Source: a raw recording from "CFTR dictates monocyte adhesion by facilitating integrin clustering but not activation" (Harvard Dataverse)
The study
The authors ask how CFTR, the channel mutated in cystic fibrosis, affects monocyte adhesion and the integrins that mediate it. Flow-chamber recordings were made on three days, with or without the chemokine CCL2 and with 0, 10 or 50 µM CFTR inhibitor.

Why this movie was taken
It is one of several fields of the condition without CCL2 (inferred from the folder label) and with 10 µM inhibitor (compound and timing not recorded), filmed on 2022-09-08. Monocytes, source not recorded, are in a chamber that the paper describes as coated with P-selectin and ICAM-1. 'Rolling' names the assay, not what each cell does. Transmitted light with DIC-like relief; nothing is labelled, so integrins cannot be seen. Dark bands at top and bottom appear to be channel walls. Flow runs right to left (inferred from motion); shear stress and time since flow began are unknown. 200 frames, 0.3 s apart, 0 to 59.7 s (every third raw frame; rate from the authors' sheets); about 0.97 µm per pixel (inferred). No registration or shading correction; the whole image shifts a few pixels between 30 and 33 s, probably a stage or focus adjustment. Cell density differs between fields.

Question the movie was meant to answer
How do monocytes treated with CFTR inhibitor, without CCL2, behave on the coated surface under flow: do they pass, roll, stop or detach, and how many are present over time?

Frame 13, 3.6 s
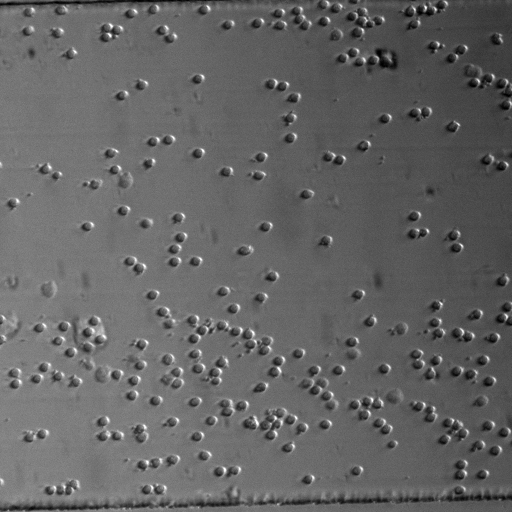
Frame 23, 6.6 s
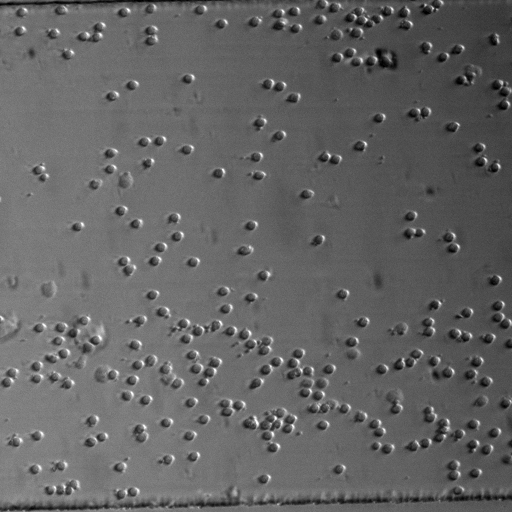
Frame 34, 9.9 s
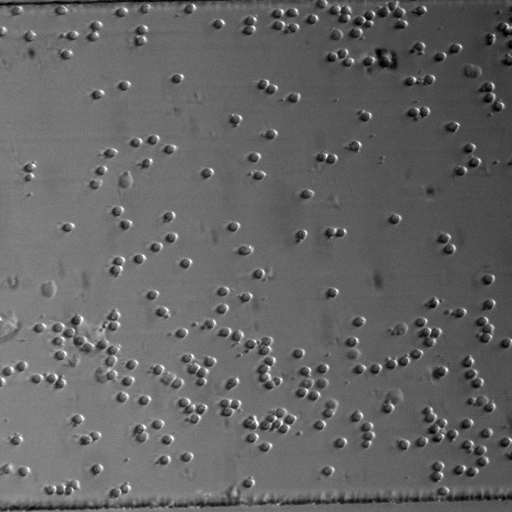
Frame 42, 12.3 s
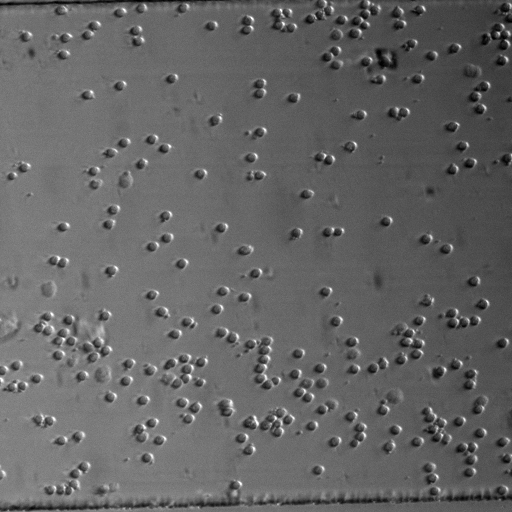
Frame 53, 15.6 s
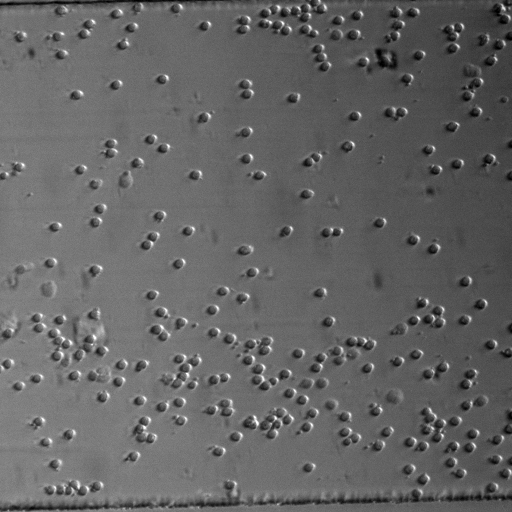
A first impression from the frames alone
Clusters appear to persist at fixed places while monocytes join and leave, like standing traffic jams. Across the contact sheets, a compact group is present at nearly the same two places for most of the minute, although most cells roll a few micrometres per second and groups around them form and break. The exchange of members is inferred from changing outlines, not from tracks. Standing jams could be seeded by one or two held cells, by pale bodies or by a patch of denser ligand. Local anchorage would then set where cells accumulate, and arrest scored there would reflect place more than the state of each cell's integrins.

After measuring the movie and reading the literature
Rolling monocytes come and go around stuck ones
One of two crowded spots has a core of stuck monocytes for the whole minute while rolling monocytes come and go beside it; 32 of 62 stuck positions are occupied again in a second recording of the same floor, but whether the stuck cells cause the queues was not settled.

Monocytes rolling over a selectin- and ICAM-coated floor might be expected to stop or not according to their own integrins. The first reader saw two crowded places that seemed to stay put while cells came and went. Tracking confirms this fully at one of the two, and leaves the cause open.

The middle place has a fixed core. Five of five core patches, a dark clump and four cells, persist in 93-100% of frames, while thirteen downstream-moving tracks visit, with a median stay of 11.7 s. The upstream place begins as a creeping pair and grows by recruitment as the field itself fills. Neither has unusual traffic, and both were chosen for looking crowded. The file is a single plane, and its frame sampling is fine enough for rollers, so neither projection nor excerpting made this.

The strongest result comes from another file. 'Field 4' of the same condition images the same floor, shifted by 62 pixels. Of 62 positions held late in field 3, 32 are held early in field 4, against at most 5 by displaced chance; both spots are crowded again. Whether the same individuals sit there is inferred, since the time between files is unknown.

Do held cells cause the queues? Movers with a held cell just downstream are slower than free ones, and head-on passage took longer than at mock sites in five of five movies, including no inhibitor and CCL2. But the within-track comparison found no slowing in 14 tracks. Cells approaching held sites were already slower in all five movies, enough to explain the delay in one. Passing to the side was slower too in two, and most head-on tracks were lost in contact. Obstruction is thus the favoured reading, not a demonstrated one.

A ligand patch should also slow cells passing nearby without touching. Near the upstream place they were somewhat slower, but within what random places show; elsewhere there was no effect. Contacts at the clusters were slower than contacts elsewhere, which several touching cells or a small patch would both produce. Pale bodies lie beside the cores.

Effects of adherent leukocytes on passing cells are known, nearest in a neutrophil and tumour-cell study; the source paper could not be read. The claim that arrest reflects place more than integrin state was not tested. A practical caution remains: fields 3 and 4 share floor and about half the held positions in it, so they are not independent samples. Whether the authors counted both is unknown.

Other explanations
Denser-ligand patch (about 20% as the main cause). For: near B, movers not touching any cell are slower, 2.14 against 2.61 um/s, and under a looser definition 1.61 against 2.28. Movers with a held cell downstream are slower at the clusters than elsewhere (B 0.28 against 1.58, 12 and 100 tracks; A 0.90 against 1.48, 10 and 105), as are those with one beside them at B (1.05 against 1.89); several touching held cells would do the same. Slower approach and slower side passage in some movies also fit. Against: the strict B difference has p = 0.14 and lies within the range of random places (5th percentile -0.52); A 2.41 against 2.73, p = 0.95; field 4 A 3.97 against 3.68 and B 3.31 against 3.47, p = 0.37 and 0.27. A patch no wider than the core is not excluded.

Crowding without a special role for held cells (about 15%): movers in contact with movers are also below free speed, and held cells nearby do not predict longer stays across random places, r = 0.06.

The same cells simply stay: true of the A core, false of the visitors.

Pale bodies as seeds (under 5%): they lie beside, not in, the cores.

Chance placing of held cells: not excluded. The 32 detected held sites in the lower field are no more clumped than random, at most 3 within 28 px against a random median of 4; the A core is undercounted.

Image artefact (under 2%): checks.

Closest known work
PMC3281875 (opened at passages), the nearest: an adherent neutrophil alters local shear; moving tumour cells are captured on its downstream side, and drag on touching cells falls. Same: a held cell alters the motion of a passing cell. Differs: tumour cell with neutrophil, capture downstream; here like cells wait beside held cells and leave.

PMC6828708 (opened at passages): adherent leukocytes, or bumps mimicking them, perturb flow and seed platelet deposits. Same: the held cell as obstacle and seed. Differs: platelets, lasting deposits.

PMC13685610 (opened at passages): integrin clustering within single monocytes; no queues in the passages read.

Older work on secondary capture and hydrodynamic interaction of rolling leukocytes is recalled, but was not found by search; a lead, not a test.

Left as new: only the instance here, and the overlap of two fields sharing about half their held positions.

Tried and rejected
- Within-track slowing on contact with a downstream held cell: not found, n = 14, p = 1.0; held cell at the side, ratio 0.93, p = 0.58; upstream, 0.80, p = 0.39; moving contact, 1.03, p = 0.59.
- A slow zone without contact: not established in either recording.
- Unusual turnover at the two spots: mover counts are ordinary.
- Held cells nearby predicting longer mover stays across random places: r = 0.06.
- Excess clumping of held cells: not found.
- Held positions shared between no-CCL2 10 uM field 2 and CCL2 10 uM field 4, which seem to share debris (weak registration, r = 0.18): 5 matches of 34, within the null (95th percentile 5).
- Field 1 against the others: no secure overlap (best r = 0.195).
- Twenty-four contact events displayed: not scored, used only as illustration.

